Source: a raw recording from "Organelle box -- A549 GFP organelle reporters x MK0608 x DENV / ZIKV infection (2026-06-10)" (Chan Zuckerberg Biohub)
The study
Live human lung adenocarcinoma cells (A549), each well carrying one GFP organelle marker and one mCherry virus reporter, are filmed with or without dengue or Zika virus, and with MK-0608, which blocks viral genome replication, or its solvent DMSO.

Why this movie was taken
It is one field of many in a collection comparing infection and drug arms, not chosen for what it shows. This field is from well C1: dengue virus plus DMSO, no drug. Top left: GFP-SEC61B, marking the endoplasmic reticulum (ER). Top right: label-free phase, one plane. Bottom left: mCherry pAL40, a dengue infection sensor; from general knowledge, not the record, such sensors are anchored in the ER and move to the nucleus if the viral protease cuts them. Bottom right: merge, GFP green, mCherry magenta. Spinning-disk confocal; 0.352 µm per pixel. Four frames, at 0, 6, 12 and 18 h after the first; filming began a few hours after virus was added, dose not given. GFP is a maximum projection that may not span the cells' whole depth. Contrast is fixed, gamma 0.7, and the brightest parts can saturate. Bleaching, drift and focus are uncorrected. Cells can move, divide or detach unseen between frames.

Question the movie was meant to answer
Do the ER marker, the sensor's location and the cells' appearance change over 18 h in a virus-exposed well without drug, and in which cells?

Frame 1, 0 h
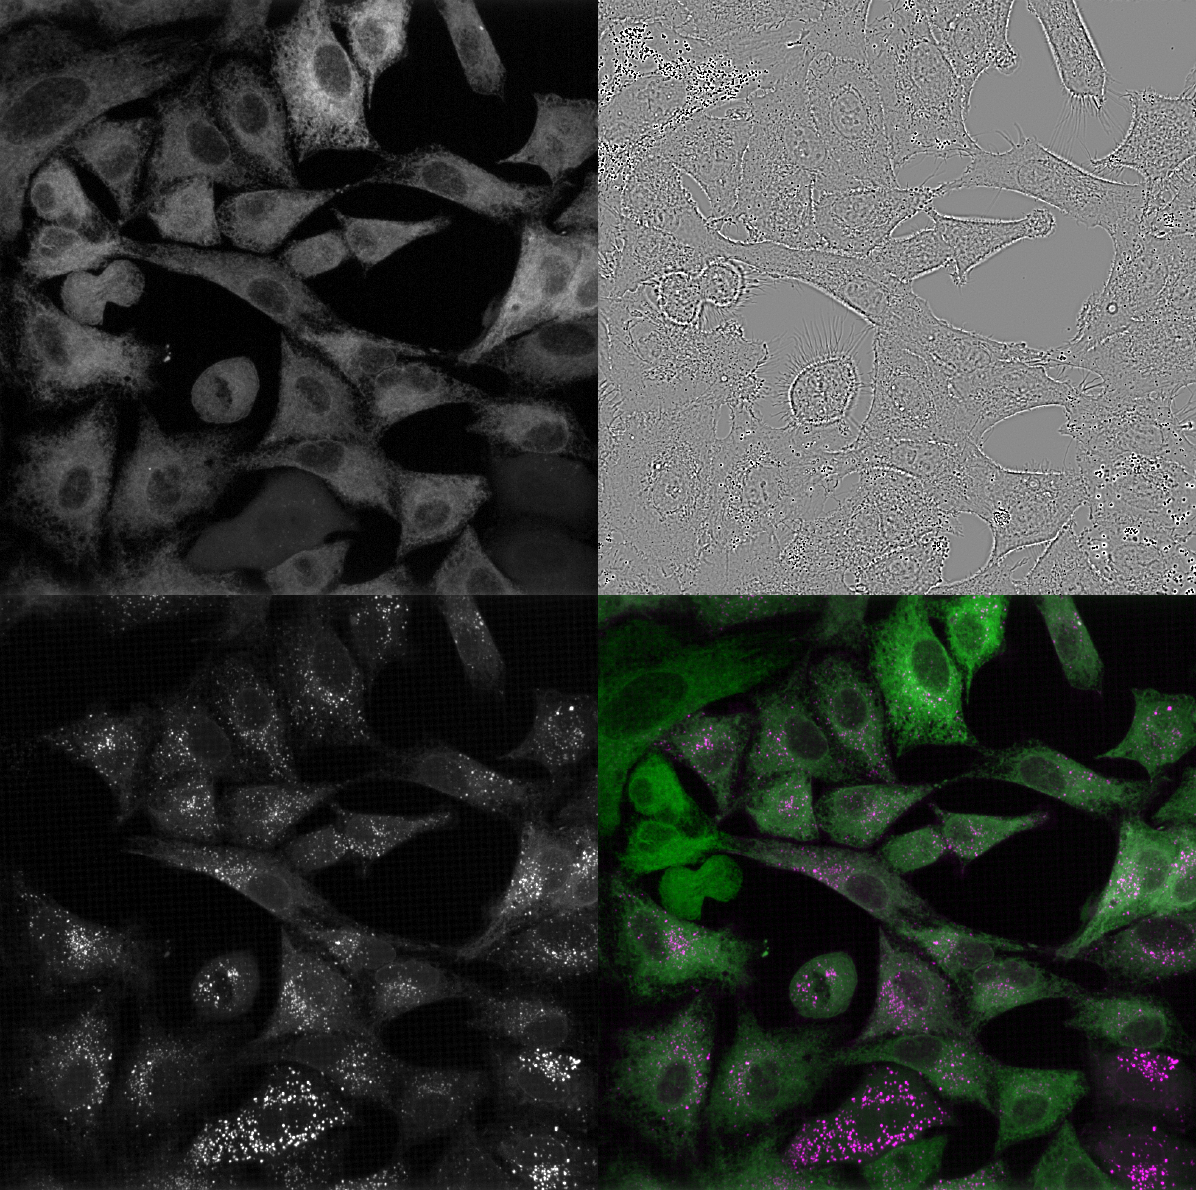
These A549 lung epithelial cells carry two reporters that follow dengue's use of the ER. SEC61B belongs to the translocon, the channel that feeds new proteins into the ER, so GFP-SEC61B outlines that membrane network. Dengue translates its polyprotein there, and in other work it remodels ER membrane into replication compartments. The viral NS2B-NS3 protease should cut the ER-anchored sensor and send mCherry into the nucleus. With only DMSO present, no drug blocks replication, so the film can show which cells reach that stage.

For now the sensor looks largely uncut: most nuclei remain darker than the cytoplasm, with faint mCherry in the cell body and around some nuclear rims. Its bright puncta, often clustered beside the nucleus, are probably sensor in lysosomes or aggregates; uninfected fields have them too, so they do not indicate infection. The ER is a fine mesh extending from the nuclear envelope in spread cells. Expression is uneven: several cells with clear GFP show little or no sensor and could not report cleavage well, while a few puncta-rich cells have little GFP.

The population is cycling. One rounded cell, held by retraction fibres, excludes ER from an irregular central area, probably mitotic chromosomes, and a sensor-poor cell nearby is pinched into two rounded halves, as in late cytokinesis. Dark nuclei do not rule out early infection, before enough protease accumulates.

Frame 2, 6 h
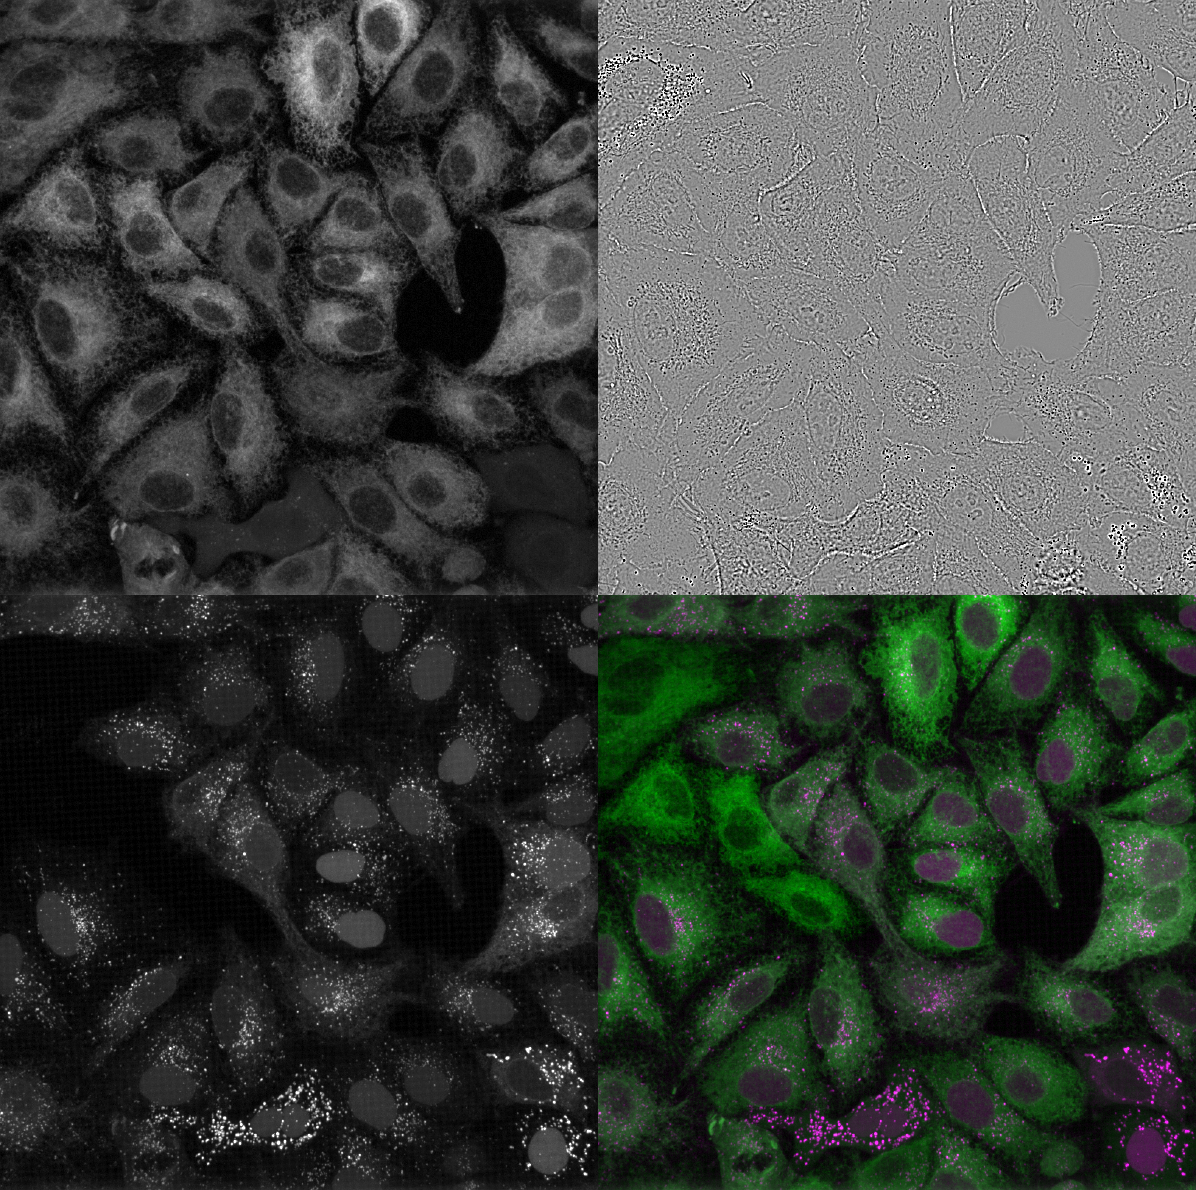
Dengue protease has probably become active in many of these cells: mCherry now fills nuclei where nearly all were darker than the cytoplasm six hours ago, as expected if NS2B-NS3 cuts the sensor off the ER and the freed fragment is imported. Nuclei in uninfected fields do not fill, so time and filming alone do not explain it. Infected fields given MK-0608 still show little filling at this age, so the incoming genomes have probably been both translated and amplified here. In other work a similar sensor began moving about 8 h after dengue was added (PMC9640912).

The response is graded. Two neighbouring central cells and one puncta-rich, GFP-poor cell have strongly filled nuclei, roughly four to six times the surrounding cytoplasm; others are near two- to threefold, and a few remain level with it or darker. Differences in infection timing, viral load or sensor level could explain this. GFP-bright cells with almost no sensor still cannot report. Puncta persist even in cells with filled nuclei, so that pool is probably not readily cleaved.

The ER remains a mesh, across the field no more concentrated than in uninfected cells, but in the two central cells it is denser beside the nucleus. This could be early remodelling or simply thicker cytoplasm. Cells have closed most gaps, and another probable mitotic cell shows that division continues.

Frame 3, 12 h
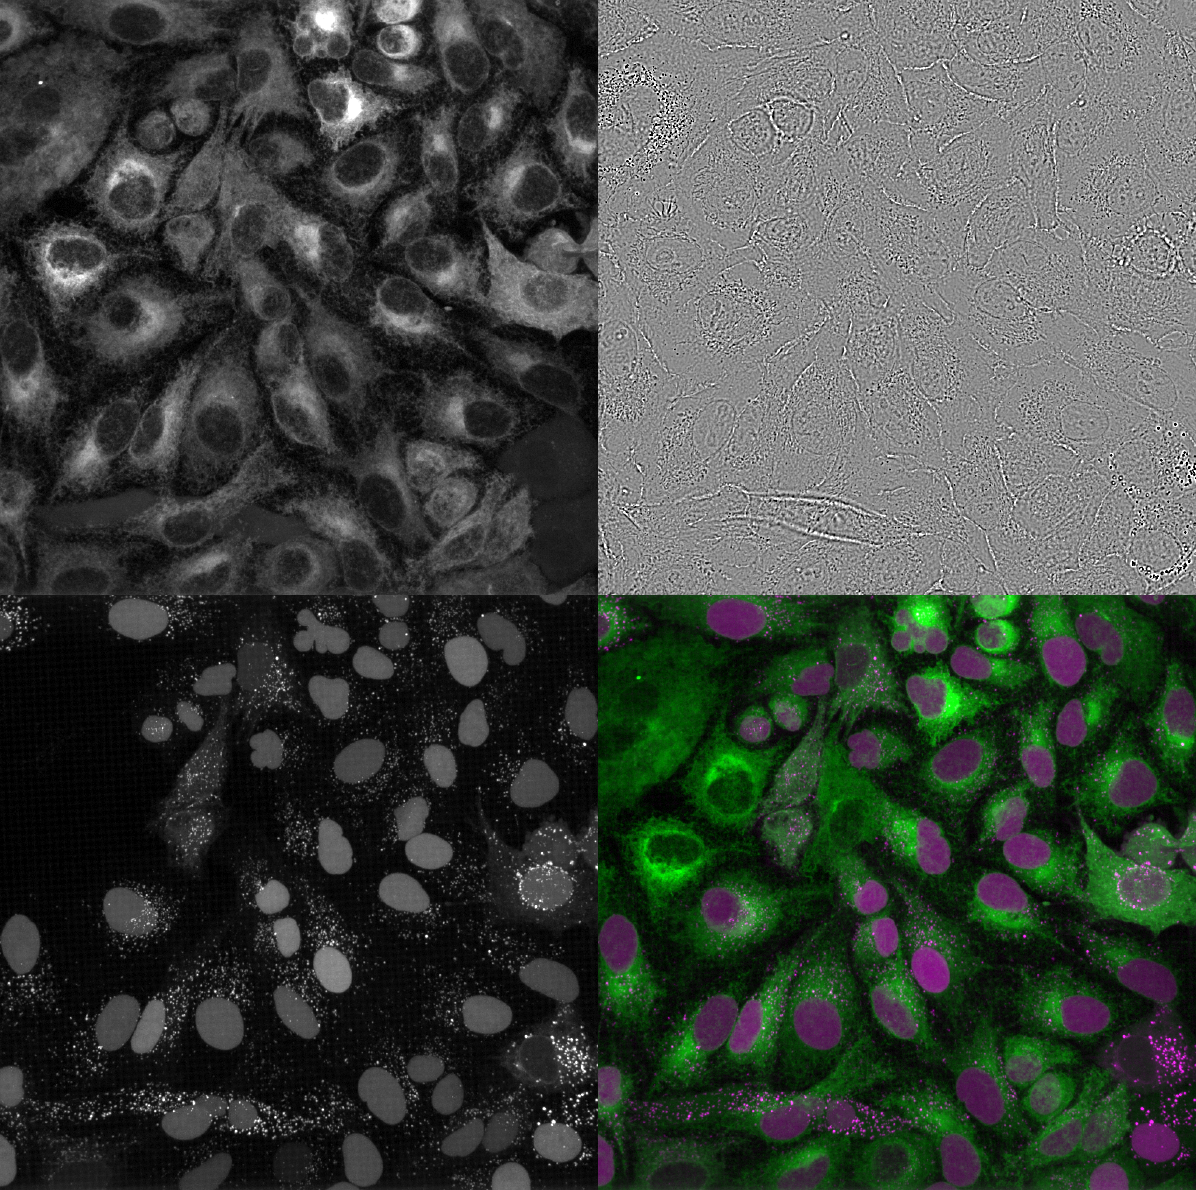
Dengue protease activity has probably spread to most cells that can report it. Nuclei are now strongly and more evenly filled with mCherry, often about ten times brighter than the cytoplasm around them, whose diffuse signal has largely gone, as if most ER-anchored sensor has been cut. Puncta are sparser in many of these cells, perhaps because the older pool turns over without being refilled; bright puncta also fade in one uninfected field, so this need not follow cleavage.

The ER is reorganising alongside this. In many cells with filled nuclei, SEC61B has gathered into a dense cap on one side of the nucleus, with a thinner network outward. Uninfected cells of the same age keep an even mesh, and MK-0608 fields form few caps. That makes remodelling likelier than thick cytoplasm for the two central cells at 6 h, and fits ER being drawn into viral replication zones, as reported for Zika and dengue (PMC10754076), though SEC61B cannot show those compartments. A few cells that keep cytoplasmic sensor have more even ER, a useful internal contrast. Two sensor-poor cells show bright perinuclear ER and may be infected but unable to report.

Several nuclei are indented or lobed, perhaps from ER crowding or faulty division; uninfected fields also contain indented nuclei and multinucleate cells. Cells have closed the gap, and rounded pairs, one still pinched between its halves, show division continuing. A long puncta-rich, GFP-poor cell has drawn into a spindle with sharply refractile edges.

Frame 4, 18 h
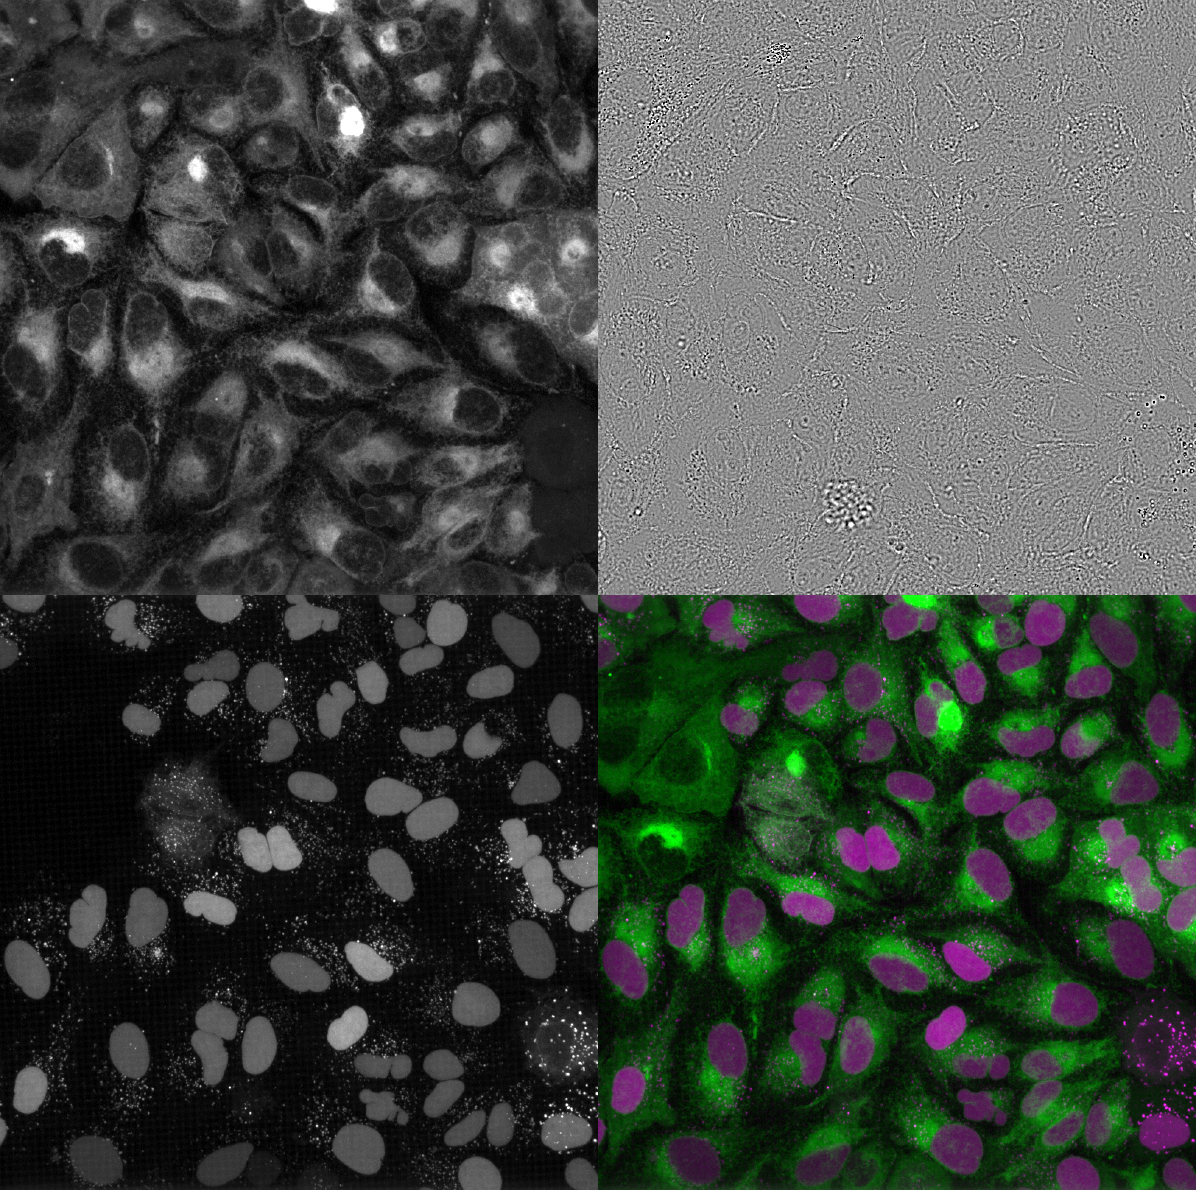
Sensor cleavage has nearly reached its ceiling: almost every cell that can report has an mCherry-filled nucleus, only about a fifth brighter than at 12 h, so the main change is now in cell structure. Two adjoining cells, probably the same pair as before, still hold diffuse sensor in the cytoplasm and have fairly even ER; a very dense ER mass at their margin probably belongs to a sensor-poor neighbour with a dark nucleus. One puncta-rich, GFP-poor cell also keeps a dark nucleus. These three are probably uninfected or lagging.

In many other cells the ER has condensed further, from broad caps into compact masses beside the nucleus, a few of them ring-shaped. Many nuclei are kidney-shaped, with the hollow facing the ER. In other work Zika gathers ER into a compact ring that bends the nucleus into a bean, and dengue forms similar rings (PMC8699624), so crowding is plausible here. But lobed nuclei also occur in MK-0608 fields with little ER compaction, and indented nuclei in uninfected ones, so crowding cannot be the only cause; failed division or fusion could explain the separate lobes and the multiple nuclei of a large cell. The sensor-poor cell whose ER ringed its nucleus now has a dense crescent on one side, making unreported infection likelier.

Uninfected fields show no comparable collapse and MK-0608 fields little, so it probably needs viral replication, acting through membrane remodelling, ER stress or both. The refractile, puncta-rich spindle cell of 12 h is gone; a cluster of vesicles in phase lies where its body was, possibly its remains. The layer stays largely intact, so widespread killing is not evident.

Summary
Dengue translates its polyprotein at the ER, where NS2B-NS3 protease can cut the ER-anchored sensor and free mCherry to enter the nucleus. At 0 h most nuclei were darker than the cytoplasm, so little sensor had been cut. By 6 h many nuclei held mCherry, to very different degrees. By 12 h most reporting cells had filled nuclei and little diffuse cytoplasmic sensor. Conversion of most cells within about 12 h suggests that most were infected by the original inoculum and ran at different speeds, rather than by later spread.

ER change became plain later. SEC61B was a fairly even mesh at 0 h, possibly denser beside a few nuclei at 6 h, gathered into caps in many cells at 12 h, and packed into compact masses in many by 18 h. ER at more than twice its local average covered 0.03, 0.2, 2.4 and 4.0% of cell area at the four times. Indented and lobed nuclei were prominent at 12 and 18 h. Dividing or probably mitotic cells at 0, 6 and 12 h show continuing division, and the layer filled its gaps without evident mass death.

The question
Yes for the sensor and ER, less so for cell appearance. The sensor's location changes clearly: dark nuclei at 0 h, graded filling at 6 h, and filling in most reporting cells at 12 and 18 h. Exceptions at 18 h include the adjoining pair with cytoplasmic sensor and a puncta-rich, GFP-poor cell. Sensor-poor cells cannot answer. The ER condenses in many converted cells at 12 and 18 h, but also in some sensor-poor ones. In phase, gaps close, and one puncta-rich cell turns refractile at 12 h and is gone at 18 h, with a vesicle cluster in its place; little else is cell-specific.

Controls point to dengue. Two uninfected DMSO fields show no nuclear filling and no rise in concentrated ER (0.1 to 0.5% throughout), while another field of this well repeats both changes. In two infected MK-0608 fields, filling is delayed, not abolished: graded at 12 h, widespread at 18 h, with little ER condensation (about 0.5%). Each control arm is one well, so well effects are not excluded, and six-hour gaps prevent tracking most cells.

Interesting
1. Compact ER masses appear at 18 h in sensor-poor cells. One sits at the margin of the adjoining pair that keeps cytoplasmic sensor, but probably belongs to a sensor-poor neighbour, as the pair's own ER stays fairly even. These cells may be infected but unable to report. Overexpressed GFP-SEC61B stacking membranes by itself is less likely, because even very GFP-bright uninfected cells mostly keep a mesh. Confidence is moderate for the pattern, low to moderate for cause. Stain dsRNA and NS3, and use electron microscopy.

2. Several nuclei are multilobed or divided into separate bodies at 12 and 18 h, and a large cell at 18 h holds several. Lobed nuclei also occur in MK-0608 fields with little ER condensation, and uninfected fields contain indented nuclei and multinucleate cells, so ER crowding is at most part of the cause; failed division or fusion could contribute. Confidence is high for the shapes, low for mechanism. Film every few minutes with chromatin and membrane markers, with and without virus.

3. A puncta-rich, GFP-poor cell keeps a dark nucleus through 18 h, while its similar neighbour has a filled one from 6 h. It may have escaped infection, restricted replication, or hold its sensor in an uncleavable pool. Confidence in their identities is moderate. Stain viral RNA and an interferon-response protein, with a lysosome marker for the puncta.

